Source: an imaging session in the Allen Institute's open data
# Starts, stops and stripes: what 48 synapses tell one quiet neuron in visual cortex

Just under the surface of a mouse's visual cortex, two synapses sit 16 micrometres apart on a forked dendrite. One is busy while the mouse stands still, surges as it sets off, and quietens once it is running fast. The other tends to burst as the mouse brakes, about a tenth of a second before the wheel stops. Ninety micrometres deeper, synapses on the same neuron follow the screen in brief, repeatable pulses and carry little news of the legs. The cell body between these streams gave only 30 clear calcium events in 65 minutes.

This is one neuron in one mouse. It shows how different the messages reaching two parts of a single cell can be, and how little of that traffic appears in its measurable output.

## The cell and the experiment

A pyramidal neuron in the upper cortex has two sets of dendrites. Basal dendrites spread around the cell body, or soma, and are known to receive mainly feedforward input from layer 4 and input from neighbouring cells. The apical tuft reaches into layer 1, where it meets feedback from other cortical areas and axons from the thalamus. Cutting off the tuft leaves such a neuron's orientation tuning intact (Park and colleagues, Nature Communications, 2019), which raises the question of what the tuft is being told.

The neuron here had spiny dendrites and a soma 109 µm deep in primary visual cortex, so it was probably a pyramidal cell at the top of layer 2/3. It carried iGluSnFR4f, a fluorescent sensor that reports glutamate release at individual synapses (Aggarwal and colleagues, Nature Methods, 2025), and a red calcium sensor. A narrow strip of the soma, stretches of basal dendrite and a tuft branch 17 µm deep were imaged together, at roughly 60 to 230 times per second depending on the place. Glutamate reveals what the incoming axons deliver, though not how strongly each moves the cell's voltage. Below, a synapse's "signal" means its brief glutamate transients, while its "brightness" also includes the slowly changing baseline.

The mouse, a 101-day-old wild-type male, had no task. It saw three film clips, shuffled versions of them, and five minutes of "zebra noise", a synthetic movie of shifting stripes, each five times. It also saw gratings drifting in eight directions, 20 times each, mixed with blank trials. It ran for 66% of the session, at a median of 49 cm/s. The clocks agreed: glutamate rose about 80 ms after a grating appeared, and a slight flicker, probably from brain movement, kept time with the stride.

Forty-eight distinct sites were bright enough to measure and had a repeatable visual response. They are called synapses below, though some may hold more than one. Half lay on six basal stretches and half on the tuft fork. Another 92 candidates, all in the deeper plane, showed essentially no visual response. They should not be counted as silent synapses. They were typically a sixth as bright, and 79 crowded into one narrow band of the image, often off the dendrite, which marks them as probable false detections. The 39 brightest distinct sites all responded to something on the screen.

## 1. Two tuft synapses mark the start and end of a run

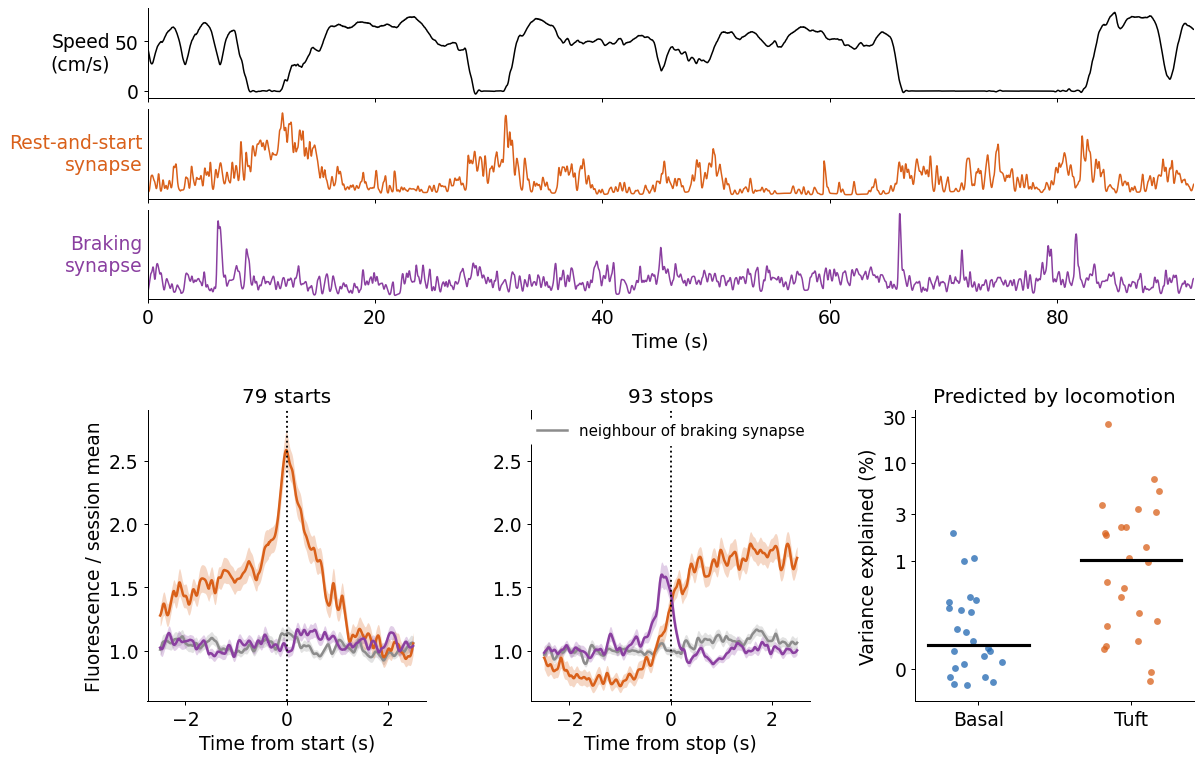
The "rest-and-start" synapse, orange in the traces, was 1.7 times as bright at rest as during running, and it brightened after 88 of 93 stops. Yet its greatest activity came as rest ended. It climbed a further 49% at the start of a run, rising on 71 of 79 starts, and two seconds later had fallen to less than half that peak. It was already up by 18% between 400 and 150 ms before the wheel got under way. Locomotion predicted 25% of its variance in held-out data.

The "braking" synapse, in purple, ignored starts. Its glutamate signal rose 2.2-fold around stops, or about 1.6-fold in the total brightness plotted above. The pulse was about 300 ms wide and peaked 95 ms before the wheel came to rest. Harder braking brought a larger pulse (rank correlation 0.43). The pictures were not the cause: the same frames of zebra noise, on other showings, evoked nothing. It was an imperfect marker, however. Large bursts accompanied 22 of 93 stops, where chance would give about four, and most of its bursts came at other times. Its stop response also grew, from 1.4-fold in the first half of the session to 2.7-fold in the second.

These two were the clearest cases of a wider difference. Locomotion predicted more than 2% of the variance in brightness at 8 of 24 tuft synapses and at no basal synapse. The medians were small, 1.0% and 0.2%, and for the transients alone only 0.3% and 0.1%. Still, the gap in brightness held without the two standouts (p = 0.002).

Movement of the brain is the obvious rival, and the tuft did flicker more with each stride than the basal dendrites. But the synapses that flickered most were not those best predicted by locomotion, and neither standout flickered more than was usual in the tuft. A neighbour 1.6 µm from the braking synapse raised its signal by only about 13% at stops. Slow shifts of focus could still contribute to the weaker effects.

Thalamic axons are known to bring locomotion signals to layer 1 (summarised by Meier and colleagues, bioRxiv, 2025). A reasonable guess is that these synapses belong to such long-range axons, each reporting a particular phase of movement. They could equally be reporting the eye movements, posture or arousal that accompany starting and stopping, none of which was measured here.

## 2. Basal synapses are sparse and reliable, above all for zebra noise

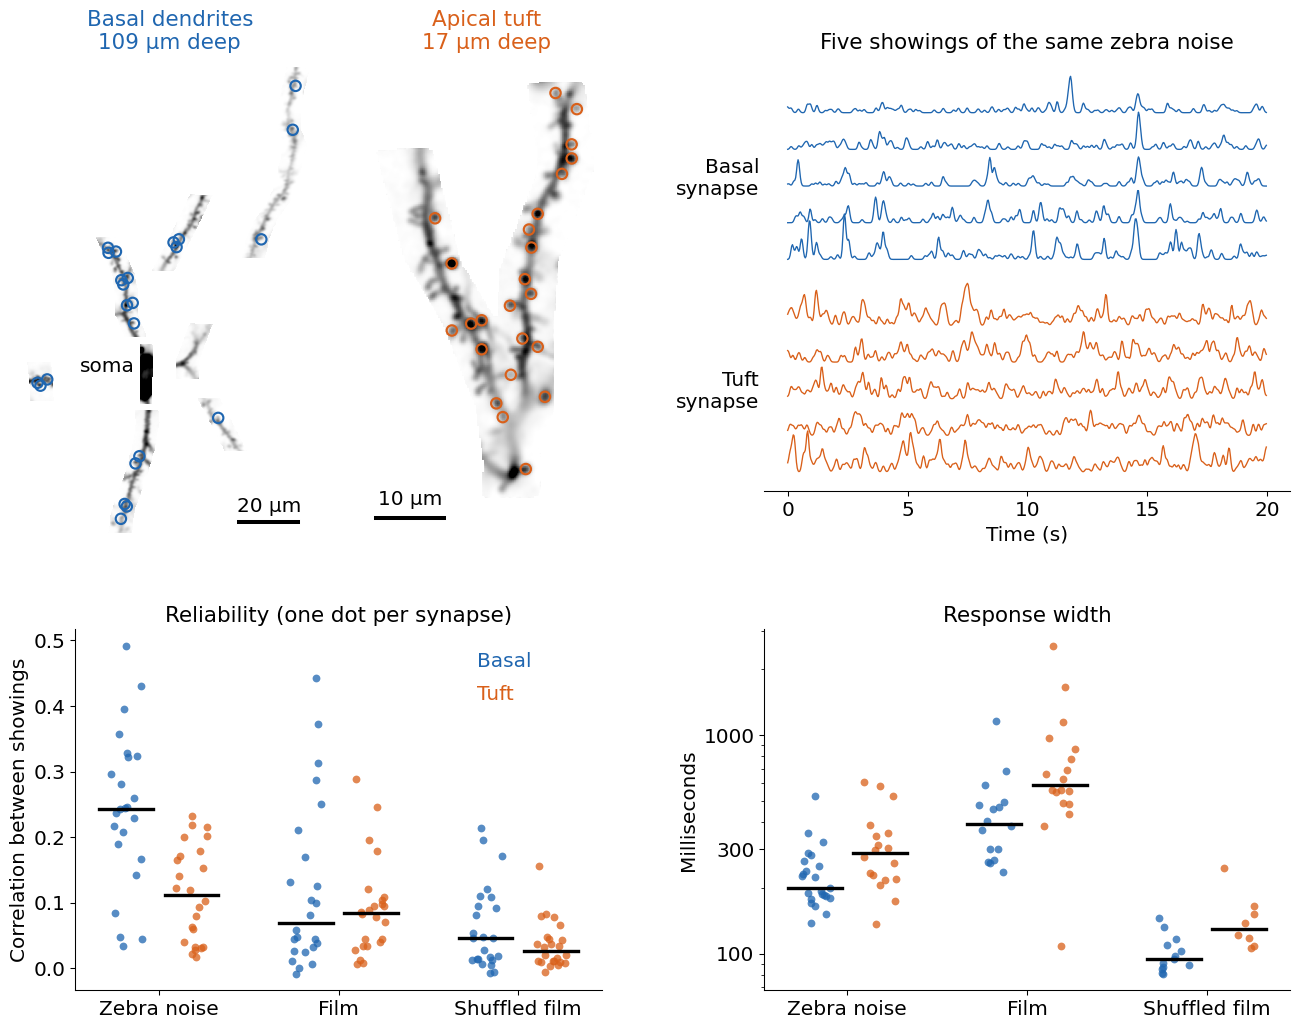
Basal synapses picked out rare moments of zebra noise and answered them again on later showings. Their reliability, the correlation between two showings in 100 ms steps, had a median of 0.24 and reached 0.49. The tuft median was 0.11 (p = 0.00006).

A basal synapse delivered 43% of its above-background glutamate signal in its favourite 5% of the movie, with the favourites chosen from other showings. A tuft synapse delivered 28%. Even the best moments often failed. In its top 1% of moments, a basal synapse gave a strong response, one in the highest tenth of its range, on 59% of showings. A tuft synapse did so on 29%. These failures could combine missing presynaptic spikes, failed release, shifts of gaze and responses lost in imaging noise.

The basal advantage vanished with natural film, where reliability was 0.07 for basal synapses and 0.08 in the tuft. Twenty of 24 basal synapses were more reliable for zebra noise than for film, against 13 of 24 in the tuft. So the tuft was not simply a noisier recording. The zebra difference also held with the mouse at rest and among synapses of similar brightness. Selection remains a worry, because depth may hide all but the best basal inputs. Counting 11 dim, unresponsive basal candidates as real lowers the basal median to 0.19, and the difference is then no longer significant.

The probable explanation is that basal axons come from cells with small, selective receptive fields, although none was mapped here. Dense moving stripes hit such a field often, whereas a film may seldom put the right edge in the right place. The zebra noise was also nominally smaller than the films, which could handicap any tuft inputs that look at the periphery.

## 3. The tuft receives a slower version of the scene

Tuft responses were about one and a half times as long as basal responses in all three kinds of movie. Their width here is the range of time shifts over which two showings still resemble each other. Among synapses reliable enough to measure, the median width was 200 ms on basal dendrites and 288 ms in the tuft during zebra noise. During film the widths were 392 and 593 ms, and during shuffled film, which only eight tuft synapses followed well enough, 95 and 130 ms (each p < 0.02).

Blurring by the sensor is an unlikely cause. A fixed blur would matter least in the slowest movie, yet that is where the gap was widest. Allowing for running left the zebra and film widths almost unchanged. Both sets of inputs also sped up about fourfold when the film was shuffled, so both take much of their pace from the picture. Shuffling left the average glutamate signal within 2% of its level during intact film, while lowering reliability at 38 of 48 synapses.

Pooled tuft input also began later, reaching half its peak 115 ms after grating onset against 81 ms for basal input. This delay is less secure than the widths. A handful of fast synapses produced the early basal rise, one tuft synapse was just as quick, and another sample of synapses might not show it.

Timescales of firing are known to lengthen up the mouse visual hierarchy (Rudelt and colleagues, PLoS Computational Biology, 2024). Slower tuft signals would fit axons returning from higher areas, although no axon was traced. They would also fit local cells that care less about an edge's exact position, and so respond for longer as it passes.

## 4. Sharply tuned inputs disagree with one another

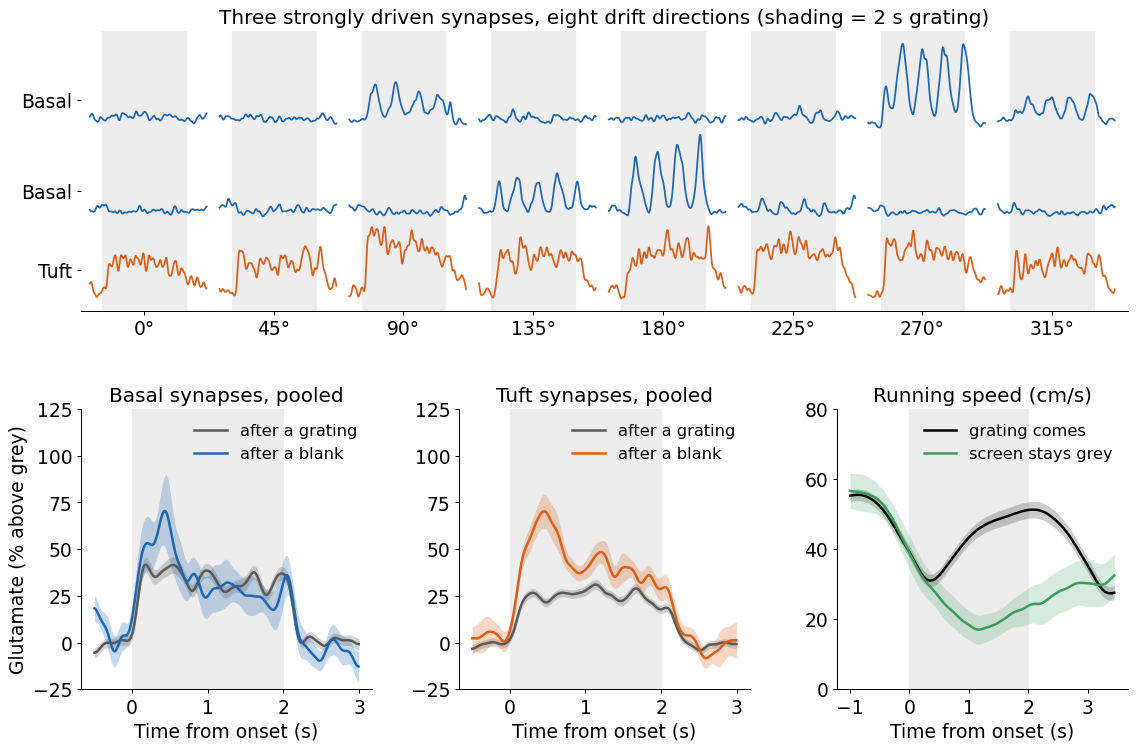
Eighteen basal and 12 tuft synapses distinguished among grating directions. At its preferred direction, a tuned basal synapse raised its signal by a median of 109% over the grey-screen level, and a tuned tuft synapse by 45%. Many basal synapses pulsed once for each passing stripe, twice a second, as the two in the figure do. That is how simple cells, the classic position-sensitive edge detectors, respond. The strongest such ripple was typically three times as large at basal synapses as in the tuft.

The basal inputs agreed only loosely on what to look for. Their preferences covered seven of the eight directions, although 14 of the 18 fell within four adjacent ones. A typical tuned synapse kept only 13% of its response when the grating was turned by a right angle, but the pooled basal input kept 49%. Every direction raised the pool, by between 16% and 58%, leaving a broad bias in place of sharp tuning.

There was no sign that similar basal inputs gathered together. The 22 pairs lying 2 to 10 µm apart had movie responses no more alike than distant pairs, with correlations near 0.01 for both. The two best-matched pairs during zebra noise, each correlating at about 0.5 after allowing for noise, lay on different dendrites 67 and 82 µm apart. The tuft showed a hint of clustering, 0.06 for neighbours against 0.02 (p = 0.02), which was not significant for zebra noise alone.

These dendrites appear to sample many differently tuned cells. If the sample is representative, any sharp selectivity in the output would need a further step, such as unequal synaptic strengths, amplification in the dendrites, inhibition or the spike threshold.

## 5. A pause strengthens a few tuft inputs

Gratings lasted two seconds and normally followed one second of grey. A blank trial stretched the grey to four seconds, and the tuft then answered the next grating more strongly. Its pooled signal rose by about 46% on those 16 trials, against 26% on the 134 trials that followed another grating. The extra input came mostly in the first second, and three synapses supplied about 60% of it. The median tuft synapse gained only 7 percentage points. Basal input, averaged over the grating, was unchanged at 38% against 37%. Its early bump in the figure is as tall as the tuft's, but was brief, variable and not significant.

The mouse itself complicated this result, because its running followed the gratings. When one disappeared, it slowed on 82 of 90 running trials, from 56 to 33 cm/s on average. If the next grating arrived, it recovered to 50 cm/s. If the screen stayed grey, it was down to 21 cm/s at the same moment. Even in passive viewing, then, a visual response can contain a movement response.

After allowing for speed, acceleration, grating direction and time in the session, the tuft's pooled gain was still 15 percentage points (p = 0.0005), and it exceeded the basal change (p = 0.007). It was not significant without the three leading synapses, or in total brightness, so these 16 trials do not establish a property of the whole tuft. The identity of the previous grating mattered little: how strongly it had driven a tuned synapse did not significantly predict that synapse's next response.

A plausible mechanism is recovery over a few seconds from broadly tuned adaptation, either in the cells that feed these synapses or at their terminals. A jolt of arousal when a late stimulus finally appears would look much the same.

## 6. Running makes the input more repeatable

Running changed the average amount of input rather little. For the same movie frames, the median synapse had a 5% larger signal during running, with two-thirds of synapses rising and the rest falling. At its favourite moments of zebra noise, however, the median basal synapse gave 37% more during running, while its background was unchanged. The median tuft synapse gave 7% more.

Repeatability rose as well. For 139 seconds of zebra noise that the mouse saw at least twice in each state, basal reliability rose from 0.19 at rest to 0.33 during running, improving at 21 of 24 synapses. Tuft reliability rose from 0.08 to 0.14, improving at 17. Film and shuffled film showed the same direction of change, although for intact film only about half the basal synapses improved. Image shake would be expected to do the opposite.

Basal synapses therefore do depend on behavioural state, even though they say little about speed. Locomotion is known to strengthen visual responses in mouse cortex, and here the benefit is already present in the glutamate arriving at the cell. Higher gain in the presynaptic cells is the probable cause, with steadier gaze during running a possible contributor.

## 7. The soma hardly answers

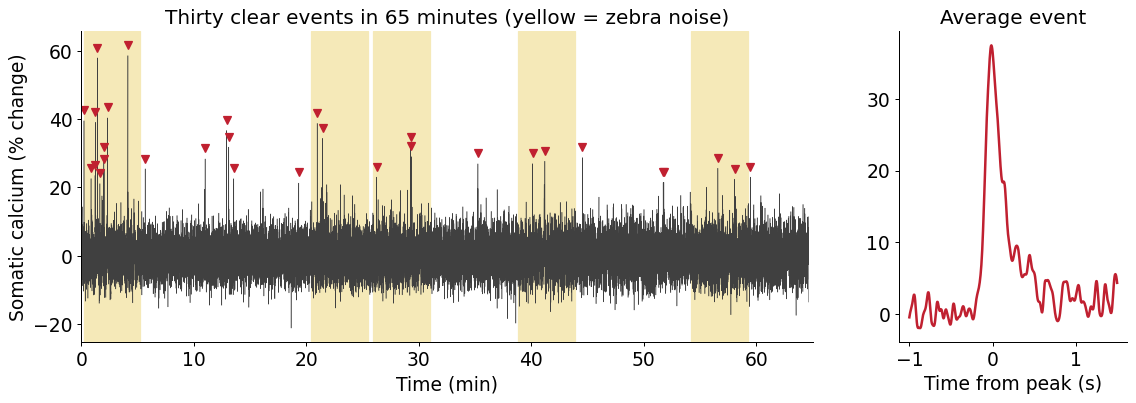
The soma produced 30 calcium events that stood five standard deviations above the noise, against one downward deflection of that size. A threshold of four standard deviations gives 54. The average clear event peaked at 37% above baseline and was about 200 ms wide. These may be bursts, with single spikes going unseen, so the count is a lower bound on activity.

No clear event occurred during the grating blocks, where an even spread would have put about four, although gratings drove many of the cell's synapses well. Nineteen came during zebra noise, which filled 39% of the session (p = 0.03). Ten of those fell in the first five minutes, however, so novelty or fading of the sensor could account for much of that preference. Only one moment of the zebra movie drew an event on two showings. About half the events came in the third of the session when the mouse was still or barely moving, but six fell in one early rest, and the excess could be chance (p = 0.12). There was no sign that the more repeatable input during running made this cell fire more.

The sampled synapses gave little warning of an event. Their pooled signal was about 16% above its usual level in the quarter second before the calcium peak (p < 0.01), by which time calcium was starting to rise, and only 6% above it in the quarter second before that. That is to be expected when 48 inputs are drawn from thousands and inhibition is invisible. One guess is that the quiet results from inputs that seldom coincide, facing a high threshold. A weak calcium signal from so small a strip of the soma could equally make a cell look this quiet.

## What this neuron suggests

In this cell, basal synapses supplied brief, selective reports of the image. The tuft fork supplied slower visual signals, a few of them stronger after a pause, alongside specific signals about starting and stopping. The division was one of degree: the tuft followed natural film as reliably as the basal dendrites did, and running made both more repeatable. With only one tuft fork sampled, the differences could belong to that branch alone.

A tempting guess is that the cell fires when a fitting image arrives below at the same time as a fitting context arrives above. Thirty events are too few to test it. What the session does show is that a neuron whose soma shows almost no calcium events can be receiving detailed reports of both the scene and the animal's own movement.

